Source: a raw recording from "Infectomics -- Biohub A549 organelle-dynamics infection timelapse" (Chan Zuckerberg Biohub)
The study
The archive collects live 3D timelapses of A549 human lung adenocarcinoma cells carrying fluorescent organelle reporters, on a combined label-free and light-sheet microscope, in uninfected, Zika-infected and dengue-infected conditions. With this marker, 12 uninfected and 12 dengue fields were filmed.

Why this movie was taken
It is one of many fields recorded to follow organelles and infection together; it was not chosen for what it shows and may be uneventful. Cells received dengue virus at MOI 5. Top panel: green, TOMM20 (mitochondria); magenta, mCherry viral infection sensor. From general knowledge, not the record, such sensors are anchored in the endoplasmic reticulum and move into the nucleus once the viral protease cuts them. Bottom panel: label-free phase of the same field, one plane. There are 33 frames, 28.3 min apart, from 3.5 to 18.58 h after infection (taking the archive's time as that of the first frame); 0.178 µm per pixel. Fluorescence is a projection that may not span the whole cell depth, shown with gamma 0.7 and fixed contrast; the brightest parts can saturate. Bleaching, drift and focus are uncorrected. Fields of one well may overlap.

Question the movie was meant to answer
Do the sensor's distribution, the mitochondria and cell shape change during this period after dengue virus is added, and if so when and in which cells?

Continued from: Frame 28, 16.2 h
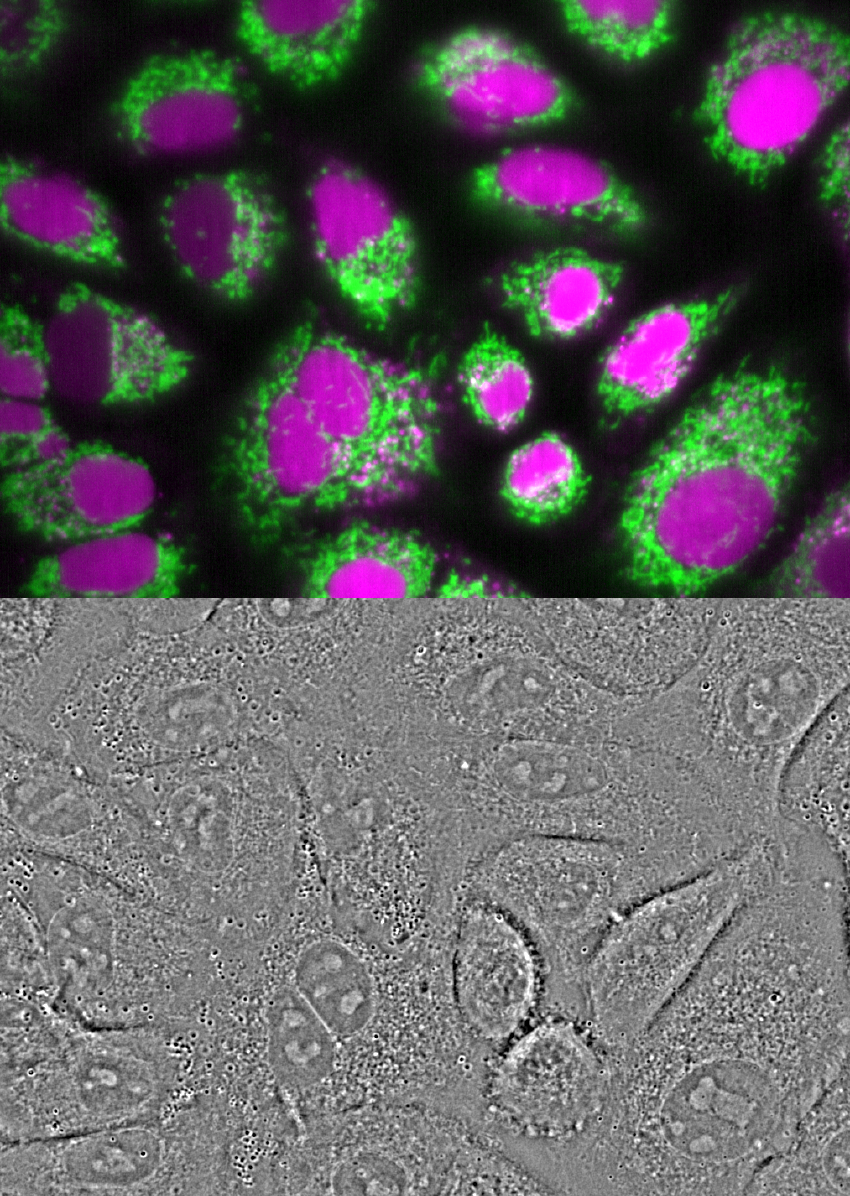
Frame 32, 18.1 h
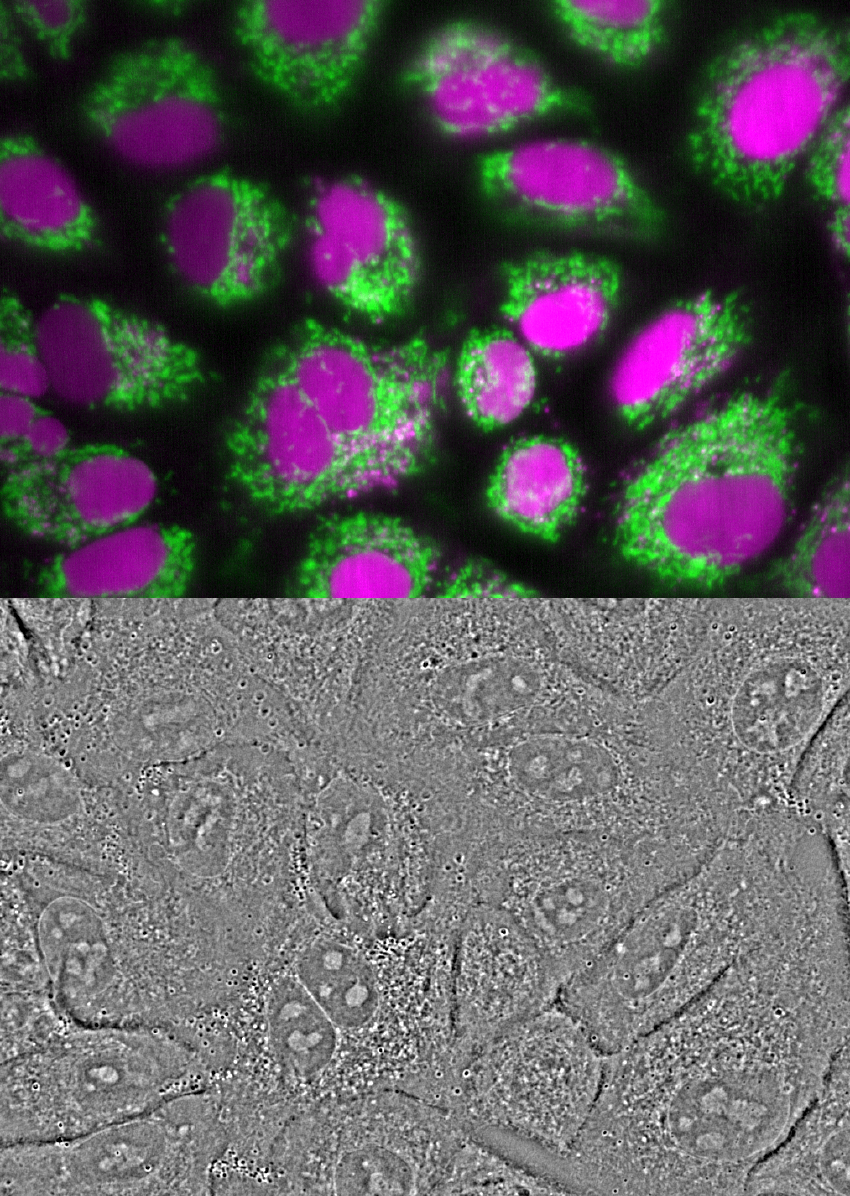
The four newest daughters return to interphase, and the left-central sisters keep loading mCherry into their nuclei, so even the latest cells now show probable protease activity. Their nuclei brighten further while the surrounding haze stays thin. The rounded, ruffled pair flattens by about 17.2 h. Its nuclei enlarge by roughly a third and lose mCherry intensity, yet each holds at least as much in total, so the fading is dilution of sensor concentrated in small nuclei at 16.2 h. The other pair's nuclei stay near saturation and regain distinct nucleoli, while the elongated daughter shifts most of its mitochondria to one side.

The large right-hand cell develops a flattened, slightly indented nucleus beside a mitochondria-poor zone by 17.6–18.1 h, and the cell left of the upper central daughters acquires a deep nuclear notch facing its mitochondrial mass. Dengue can gather ER into perinuclear replication compartments (PMC10754076), which might press on a nucleus. Ordinary centrosome or Golgi positioning could do this too, and uninfected wells also contain notched nuclei, so the shape alone is not a sign of infection. Mitochondria remain networked and no cell visibly dies.

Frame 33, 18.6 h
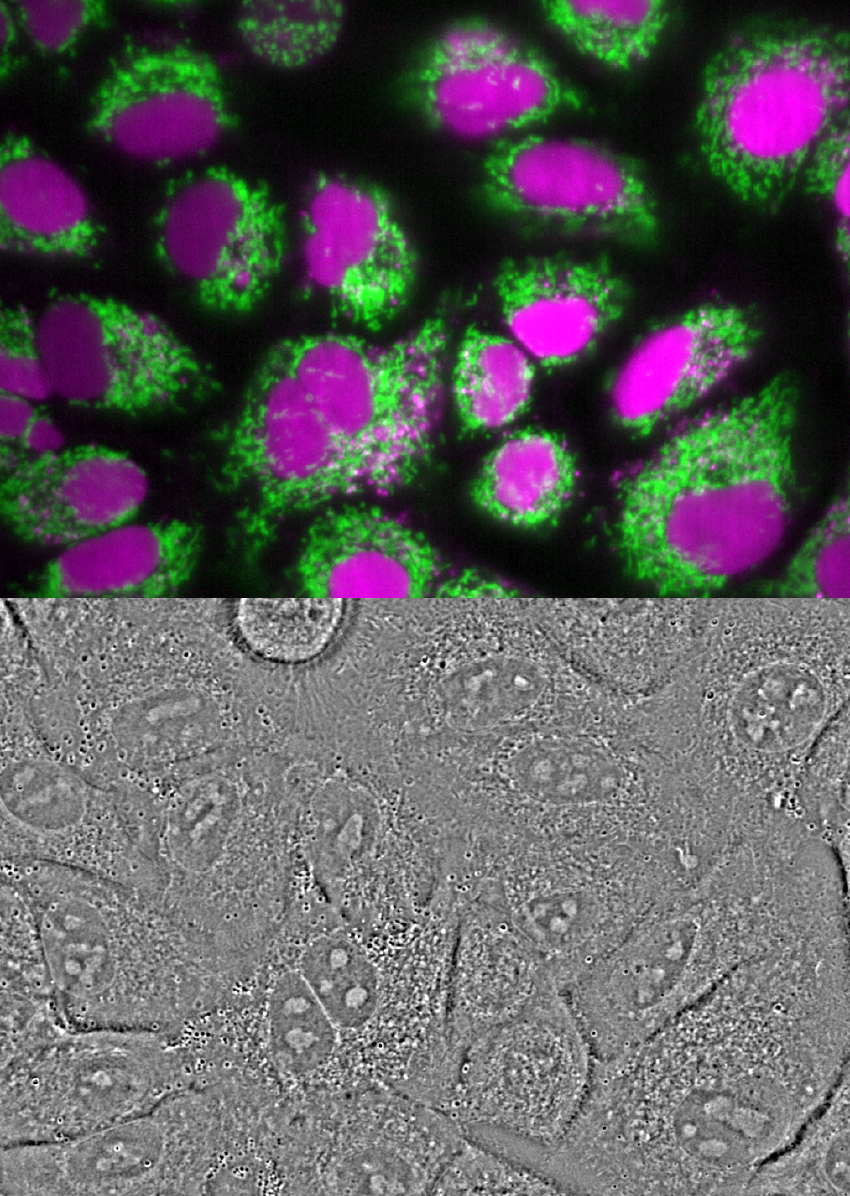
The top-edge cell, left of centre, appears to enter mitosis in the last half hour. Spread at 18.1 h with moderate nuclear mCherry, it is round at 18.6 h, its sensor reduced to a faint diffuse haze and its TOMM20 network broken into scattered short pieces. This fits nuclear envelope breakdown releasing soluble sensor, as in the earlier divisions. Fine lines radiating from its base are probably retraction fibres holding it to the substrate. Its smooth outline argues against blebbing death, but no chromosome plate is clear and the movie ends before cleavage.

Elsewhere sensor distribution hardly changes. The left-central sisters are still the dimmest of the tracked cells, but their nuclei are now about three times as bright as at 12.9 h. The notched and flattened nuclei persist beside their mitochondria, so these shapes are not single-frame flicker, though their cause stays unresolved.

Over the whole period, sensor switching begins at about 6–8 h in the earliest cells and about 14–15 h in the latest, while mitochondria rearrange mainly with division and shape change, without general collapse. In uninfected wells filmed over the same hours nuclei stay dark and the cytoplasmic haze persists, so dengue is the likely cause.

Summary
Dengue RNA is translated at the ER, where the viral protease matures the polyprotein. If this sensor works as expected, the same protease frees mCherry to enter the nucleus, so nuclear signal reports viral translation rather than entry. From 3.5 to about 6 h, A549 cells keep mCherry mainly in perinuclear haze and puncta, with weak nuclear signal. A small nuclear rise starts at about 6–7 h in the upper-right, indented-nucleus and large right-hand cells. In the first two, the nucleus overtakes the cytoplasmic haze at about 7.3–7.7 h. The upper central daughters follow by about 8 h, most other cells at about 9–13 h, and the round cell, slow until about 11 h, climbs until 14.8 h. The left-central sisters switch last, from about 14–15 h. As nuclei fill, ER haze fades to about a third of its starting level across the field, while bright puncta persist.

Mitosis continues throughout, at about 6–9 h and again at 15.3–15.8 h in two strongly positive cells; a top-edge cell is round at 18.6 h. TOMM20 fragments during division and spreads again afterwards. In interphase, mitochondria shift with cell and nuclear shape but stay distributed. Nucleoli and attachment persist, and no cell visibly dies.

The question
The sensor part is answered. Every cell followed here switches, at times spread over about 8 h. The upper-right, indented-nucleus and round cells show it best. Three fields from one uninfected well, filmed over the same hours, show no such switch and keep their haze, even after mitosis, while a second dengue field from this well switches similarly. Dengue is therefore the likely cause; rising sensor expression or background cleavage explains it poorly. A similar reporter moved from about 8 h in dengue-infected cells and not in mock cells (PMC9640912). No viral stain confirms infection cell by cell, and saturation hides late increases in the brightest nuclei.

Mitochondria and cell shape also change, but the largest changes accompany mitosis. Interphase shifts begin in cells before they switch and occur in uninfected wells too, where one-sided mitochondria and notched nuclei are common. No dengue-specific mitochondrial change or collapse is evident by 18.6 h.

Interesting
1. Two strongly sensor-positive cells divide, and their small daughter nuclei are bright at 16.2 h. In the pair where it can be measured with little saturation, the two nuclei together hold about as much mCherry as the mother's did. Cells may tolerate protease activity through mitosis and pass on cut sensor, and probably infection. I am confident of the divisions and of sensor inheritance, less so of infection. Test by tracking lineages with dengue RNA or NS3 staining, and by adding a protease inhibitor or using an uncleavable sensor.

2. Sister cells only partly share timing. The upper central sisters both switch early and the left-central sisters both late, but the pair born at 8.7 h diverges, one nucleus lagging by about 2 h and staying about half as bright. Shared viral load or sensor expression could set timing within a family, with unequal inheritance breaking it. Confidence is low, with three pairs. Test by comparing sister and unrelated cells across fields, normalising to total sensor.

3. The earliest cells slow or plateau at about 11–13 h, when their ER haze is largely gone. The sensor may run out of uncut substrate, so nuclear brightness would report onset well but late protease activity poorly. The haze loss is measured; the cause of the plateau is a guess. Test by comparing nuclear signal with NS3 level in the same cells, or with a sensor of faster turnover.

